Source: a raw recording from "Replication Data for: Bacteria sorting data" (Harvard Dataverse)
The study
The authors pass Group A Streptococcus through a deterministic lateral displacement (DLD) device, a microfluidic pillar array that sorts particles by effective size, and film bacteria in the array, at outlets and in batch. The wider work concerns how the shape of non-spherical objects affects such sorting.

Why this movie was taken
It is one of several short clips of passages along pillar rows in device 1, cropped by the authors to about two rows, apparently in the section with the first critical diameter (inferred from the label). Large fixed circles are pillars, not cells; small moving objects are bacteria or clusters (inferred). Flow runs left to right. The species is non-motile, so movement is passive; whether the bacteria were alive is not recorded. Top: transmitted light (probably brightfield), no fluorescent marker. Bottom: same frames, smoothed, with static background and pillar vibration subtracted; mid-grey means no change, dark and bright are optical contrast, faint pillar outlines are artefacts. All 93 frames of the clip are shown, 40X by file name, enlarged 2x, JPEG-compressed. Frame interval, scale, flow rate and strain are unknown. No stimulus is recorded. The clip may be uneventful.

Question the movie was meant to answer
What path does an object carried by the flow take relative to the pillar rows, and do its orientation or shape change on the way?

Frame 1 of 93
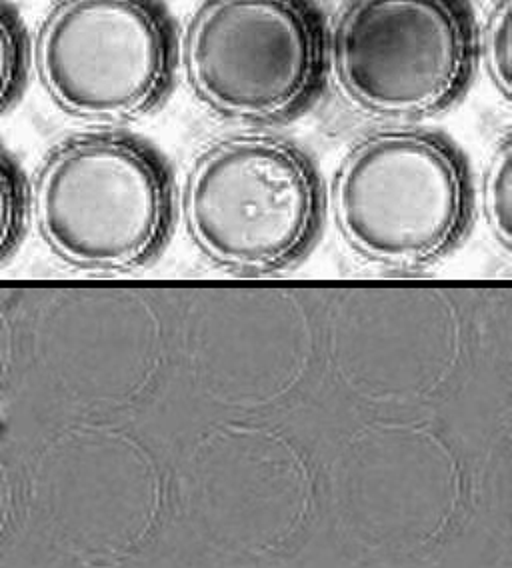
Group A Streptococcus (*S. pyogenes*) is a non-motile coccus of just under 1 µm that divides in successive parallel planes. Daughters that stay joined by their walls form pairs and chains (streptococci in general [PMC11084685]), and chains can also clump, so one culture holds objects with very different effective sizes. In a DLD array, as known from other work, each pillar splits the flow into streams. A small object stays in its stream and zigzags between rows, while one whose effective radius exceeds the critical value is pushed by the pillar into the next stream and is bumped along the row [PMC8951003]. For a chain, that radius depends on how it turns, bends and rolls against the pillar, and the clip probes this by following passive passage along two rows.

At present no bacterium between these pillars is sharp enough to size. Three weak contrasts stand out from the nearly flat background. A small one sits at the upstream edge, level with the lane between the rows, probably a cell or chain just entering. An elongated streak lies beside the upstream upper pillar, and a very faint spot sits on the downstream shoulder of the last lower pillar; these may be out-of-focus bacteria. The beaded, crooked structure over the middle lower pillar nearly vanishes on subtraction, so it is stationary. It may be a stuck chain or a surface defect, but it is not being sorted.

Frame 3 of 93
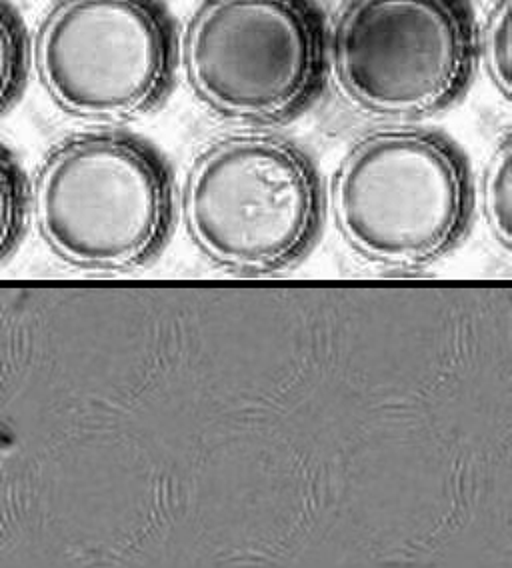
A bacterial object is now being carried into the view, which supports the earlier guess that the edge contrast was a cell or chain arriving. Over these three frames it goes from a sliver to a compact dark body with a bright fringe, slightly elongated and tilted down toward the lower row. It is just past the upstream lower pillar and shifts a little toward that row as it advances. Probably it follows streamlines that curve around the pillar's shoulder and spread into the space behind it; in an array like this, such a dip alone does not separate zigzag from bump. Part of it may still lie outside the view, so the growth is entry, not a change of shape, and a pair, short chain or small clump all remain possible.

The fainter elongated contrast beside the upstream upper pillar also creeps downstream, so it is carried material and not part of the pillar, perhaps another chain out of focus. The very faint spot near the last lower pillar moves downstream faster than either, so the flow there carries something small or well out of focus. The beaded structure on the middle lower pillar stays put.

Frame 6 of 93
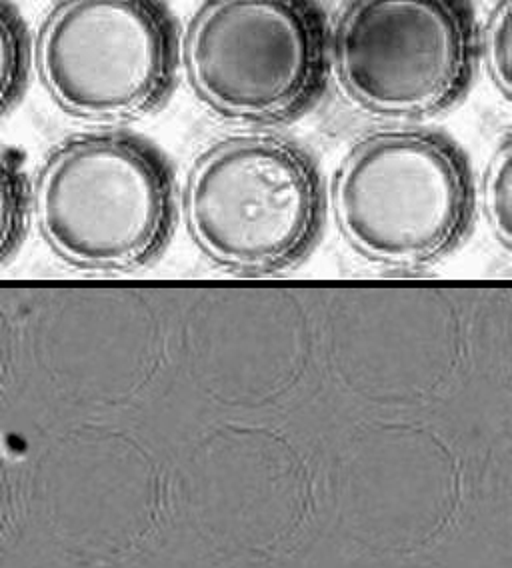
The bacterial object is now wholly in view, so its outline can be judged. It is a compact, slightly elongated body with its downstream end tilted toward the lower row. That form fits a pair, a short folded chain or a small clump better than a long extended chain, but single cocci are not resolved. Since frame 4 it has advanced by less than its own length, keeping much the same tilt, with no clear tumbling or bending.

Its drift toward the lower row continues, carrying it into the recess between two neighbouring pillars of that row. The flow there is probably slower and dividing: one stream slips through the gap, the other rises over the next pillar. Its choice between zigzag and bump therefore still lies ahead.

The fainter contrast in the upper row sinks into the equivalent recess and becomes shorter and rounder. A chain turning end-on or changing focus could explain this, but it remains weak.

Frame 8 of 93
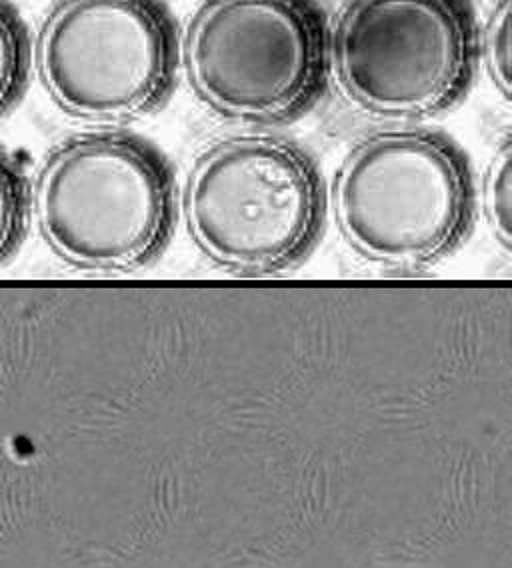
The bacterial object keeps riding passively into the recess between two lower-row pillars, still dipping slightly as it moves downstream at a fairly even pace. It has not yet met the next pillar's shoulder, so neither zigzag nor bump is decided. Its long axis has begun to turn: the downstream end sinks by about 10° over these frames, so the body stands steeper and looks a little broader and blockier. Fluid nearer mid-lane should run faster than fluid beside the row and would turn a short chain or clump in this sense; there is no clear bending.

Farther downstream, a very faint spot in the space between the last pillars travels nearly twice as far over the same frames, rising slightly toward mid-lane. It may be a single coccus or out-of-focus cell. Its speed fits faster flow nearer the lane centre, while the larger object sits in slower fluid close to the lower row.

The weak upper-row contrast looks elongated again, so its earlier rounding cannot be taken as a real turn.

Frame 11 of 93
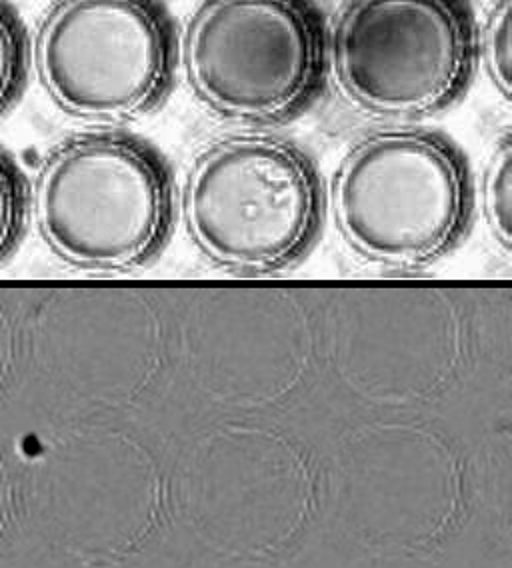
The bacterial object has reached the turning point of its dip. Its drift toward the lower row has stopped, and over these three frames it moves almost straight downstream, by somewhat less than half its own length, toward the upstream shoulder of the next lower-row pillar. Probably it rides a streamline that has spread into the recess and is about to lift over that pillar, rather than the stream entering the gap. Levelling this early could simply be the flow dividing; the pillar need not have touched it. A rise would favour continued travel along this lane, but would not by itself distinguish bumping from an unswitched stretch of zigzag.

Its body keeps turning in the same sense: the downstream end sinks further, and the long axis now stands about 60° to the row, compared with about 40° when it first came fully into view. It therefore looks more upright and rounder, and also paler in transmitted light. Shear beside the row, where the near-pillar fluid lags, would rotate a stiff pair or small clump this way; part of the rounding and fading could be focus or a roll, and bending is not resolved.

The faint downstream spot still travels faster, now about one and a half times as far, and nears the edge of view.

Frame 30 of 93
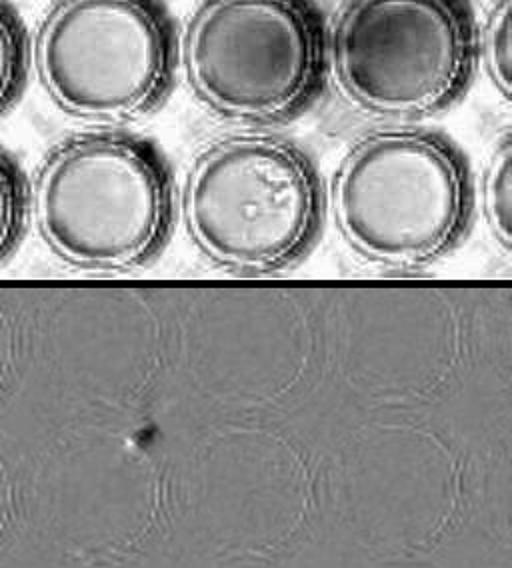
The bacterial object has followed the stream that rises over the lower-row pillar instead of dropping through the gap before it, as the earlier levelling suggested. It climbed the upstream shoulder, crossed the crown close against the pillar's edge and is now descending the downstream shoulder. Its pace roughly tripled near the crown and fell again afterward. A passive particle would do this where the same flow squeezes through the narrowest part of the lane. It shows no sign of sticking.

Staying this close to the pillar fits bumping, but an unswitched stretch of zigzag would look similar; contact is not resolved. The next gap offers another test.

The object still reads as one compact body, and it went on turning before the pillar's edge blurred it: its long axis stood nearly upright around frames 12–17 and now leans with the downstream end raised. That continues the earlier sense of rotation. Edge fringes hide the body over the crown, so the amount of turn there, and any bending, cannot be told. The faint downstream spot left the view around frames 12–13.

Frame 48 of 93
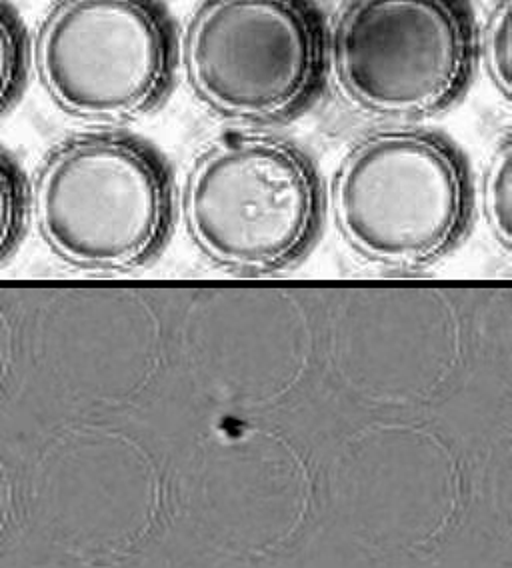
The bacterial object has passed the second gap in the lower row and stayed in its lane. It dipped into the recess, levelled out, then climbed the next pillar's upstream shoulder, where it now lies against the edge. Passing two gaps in a row strengthens the case for bumping, but a zigzagging particle can also pass several pillars before switching, and contact is still unresolved. Its advance was slow in the recess and roughly tripled by the shoulder, as expected where the flow narrows.

Clear of the pillar's edge, its orientation reads well again. One compact, elongated body rotated from downstream end up to nearly level, then appeared rounder and tilted the other way, the same sense of turning as in the first recess. Faster fluid on its mid-lane side would turn it in this sense, so shear probably drives the rotation. It did not meet this recess in the same posture: at the first dip its downstream end pointed down, here up. The last part, including the notched outline, overlaps the pillar edge, so bending or separating cells cannot be claimed.

An elongated contrast in the upper row, probably another chain, came into view as it dipped into the matching recess. It kept its tilt, moved more slowly than the main object, and is now almost out of view again as the upper row's next crown lies beyond the frame.

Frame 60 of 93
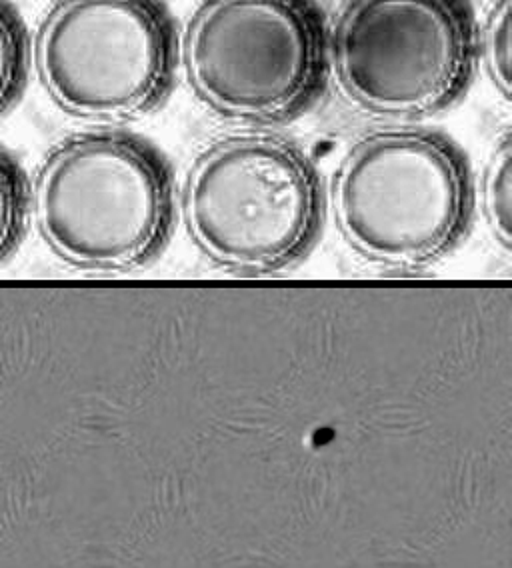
The bacterial object has tumbled while being carried over the middle lower-row pillar. Its long axis stood nearly upright just past the crown, then leaned downstream and flattened, so the downstream end is now slightly raised, much as it was in the previous recess. That amounts to about half a turn over this pillar, in the sense expected where fluid beside the pillar lags mid-lane fluid; contact could add torque but is not resolved. The object again reads as one compact, elongated body clear of the pillar, so the earlier notch was probably edge overlap rather than separating cells.

Its advance slowed by about half after the crown as the lane widened. It now sits at the mouth of the third gap with its descent levelling; passage there is undecided.

A faint blur swung around its mid-lane side and then faded. It stayed on the side facing away from the pillar and vanished clear of the crown, so it may be an optical effect of the pillar edge; an out-of-focus chain end or a separate cell is also possible. Another faint contrast, possibly a bacterium, follows over the previous pillar along a similar path.

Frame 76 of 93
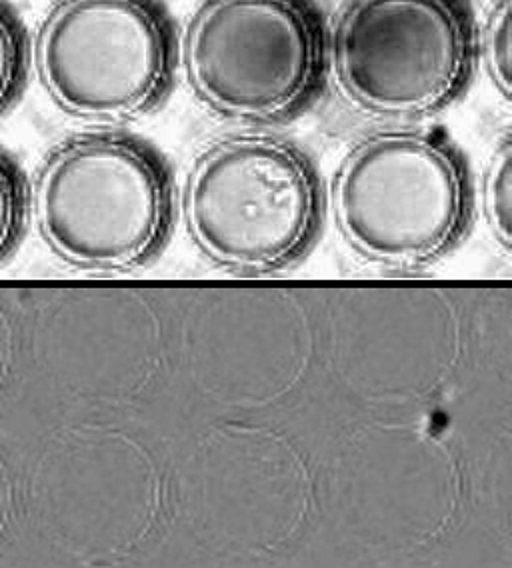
The bacterial object has passed the third gap in the lower row and again stays in its lane, riding over the next pillar. It climbed out of the recess, crossed the crown against the pillar's edge and is just starting down the far shoulder, its pace more than doubling in the narrowing and now easing. Three gaps without a switch further favour bumping, although a long-period zigzag is not excluded and contact remains unresolved.

The body made nearly another half turn in the same sense: it levelled, dipped its downstream end, stood upright past the crown and now leans downstream. Such repeatable rotation suggests a fairly rigid body turned by shear near the pillar. Its striped look over the crown is edge interference, not separating cells.

The faint blur returned over this crown and again swung around the mid-lane side. It keeps to the side facing away from the pillar, as light bent at the pillar's edge would. Another object filmed in the same field casts a similar blur that does not follow its own long axis, so an optical effect now seems likelier than an attached chain end or a separate cell.

The faint follower also passed the second gap without dropping through.

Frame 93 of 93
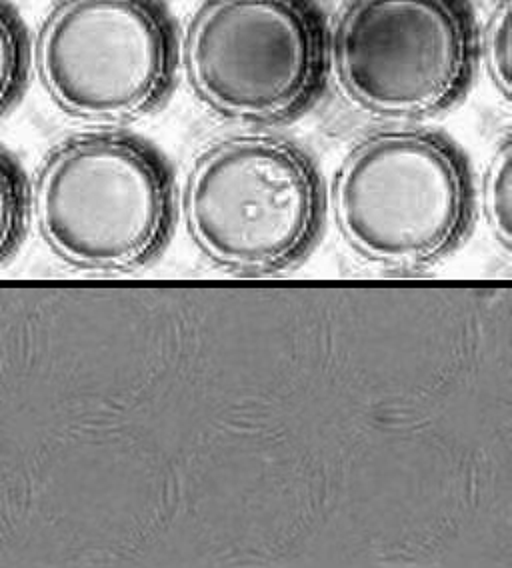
The bacterial object has left the view still in its original lane, on a path that carries it over the mouth of a fourth lower-row gap. It dipped into the recess, slowed and levelled, then rose toward the next pillar before crossing the downstream edge around frames 89 to 91. Four gaps without a switch fit bumping best, but a longer zigzag period and unresolved contact leave the mode unproven.

Clear of the pillar, the body looked two-lobed, suggesting a pair or two joined clumps. It turned in the same sense as before: downstream end raised, then level, then slightly lowered. Shear thus probably keeps tumbling a fairly stiff body; no bending or separation shows.

The faint follower, a small blur, cleared the third gap, sped up by about half and now merges with the fringes over the next crown. It was not seen switching either, so this path alone does not prove supercritical size.

An upper-row contrast dips into view beside the last upper pillar. Similar contrasts showed in the upper row's earlier recesses near frames 8, 38 and 66, so this is probably one object advancing a pillar about every 25–30 frames and staying with its own row. A second, fainter contrast passed the first upper recess early in this interval.

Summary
Group A streptococci cannot swim, so flow and pillar encounters set their paths through the array. Division leaves cells joined as pairs or chains, making effective size depend on shape and orientation. Here one compact, elongated object, probably a pair, short folded chain or small clump, entered by frames 1–6 and rode along the lower row until it left around frames 89–91. Every 22–28 frames it repeated one cycle: it sank into the recess between pillars, slowed, levelled, then climbed and sped up two- to threefold over the next pillar. It passed the recesses near frames 10, 37, 61 and 83 without dropping into a gap. It tumbled throughout in one sense, about half a turn per pillar after the second recess, probably driven by shear, and never visibly bent, split or stuck. A fainter follower took a similar lane later, crossing the second recess near frame 68. Probably one further object rode the upper row, visible only in its recesses, near frames 8, 38, 66 and 91. Growth and division are not seen.

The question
The movie answers this partly. The path is clear: the main object undulates along one lane and never switches through the lower row. Frames 30, 48 and 76 show it at pillars; the kymograph shows its dip at the second recess (about frames 34–42) and nothing entering that gap. This fits bumping and agrees with the authors' own label for the clip, "displaced", but four gaps cannot exclude a longer zigzag, and contact is unresolved. Orientation clearly changes, from frame 6 (downstream end low) through nearly upright (frames 12–17) to frame 60 (downstream end slightly raised), with upright stages just past the second and third crowns. Intrinsic shape appears constant; apparent lengthening, stripes and notches occurred against pillar edges, so small bending remains undecided.

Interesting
1. The object tumbles about half a turn per pillar over the last two pillars it crosses, meeting the second, third and fourth recesses in nearly the same posture, but it met the first with its downstream end down. The array might draw the rotation of a stiff cell group into step with the pillars, or the match may be chance: another object filmed in the same field changes posture from recess to recess. In other DLD work rotation is thought to make displacement more likely [PMC9611613]. I am confident of the turning, not of phase locking. Tracking many pairs and chains at several flow rates would test it.

2. A faint blur swings around the main body at each crown, with a trace just ahead of it near frame 33. It keeps to the side facing away from the pillar and vanishes in the open, and another object in the same field shows a similar blur that does not follow its long axis. An effect of the pillar edge on the light is therefore likelier than an out-of-focus chain end that would make the object larger than it looks. My confidence is moderate. Focal stacks, or a membrane or DNA stain, would decide.

3. The faint follower goes from the first crown to the second in about 18 frames against the main object's 26, and passes the recesses nearer mid-lane by a third to half of that object's length. It may be a smaller unit in faster fluid, but its depth and true size are unknown, and a small object would not be expected to ride farther from the pillar merely because it is small. My confidence is low to moderate. Dispersing chains by mild sonication, then tracking size and lane over more pillars, would test whether small units eventually switch.

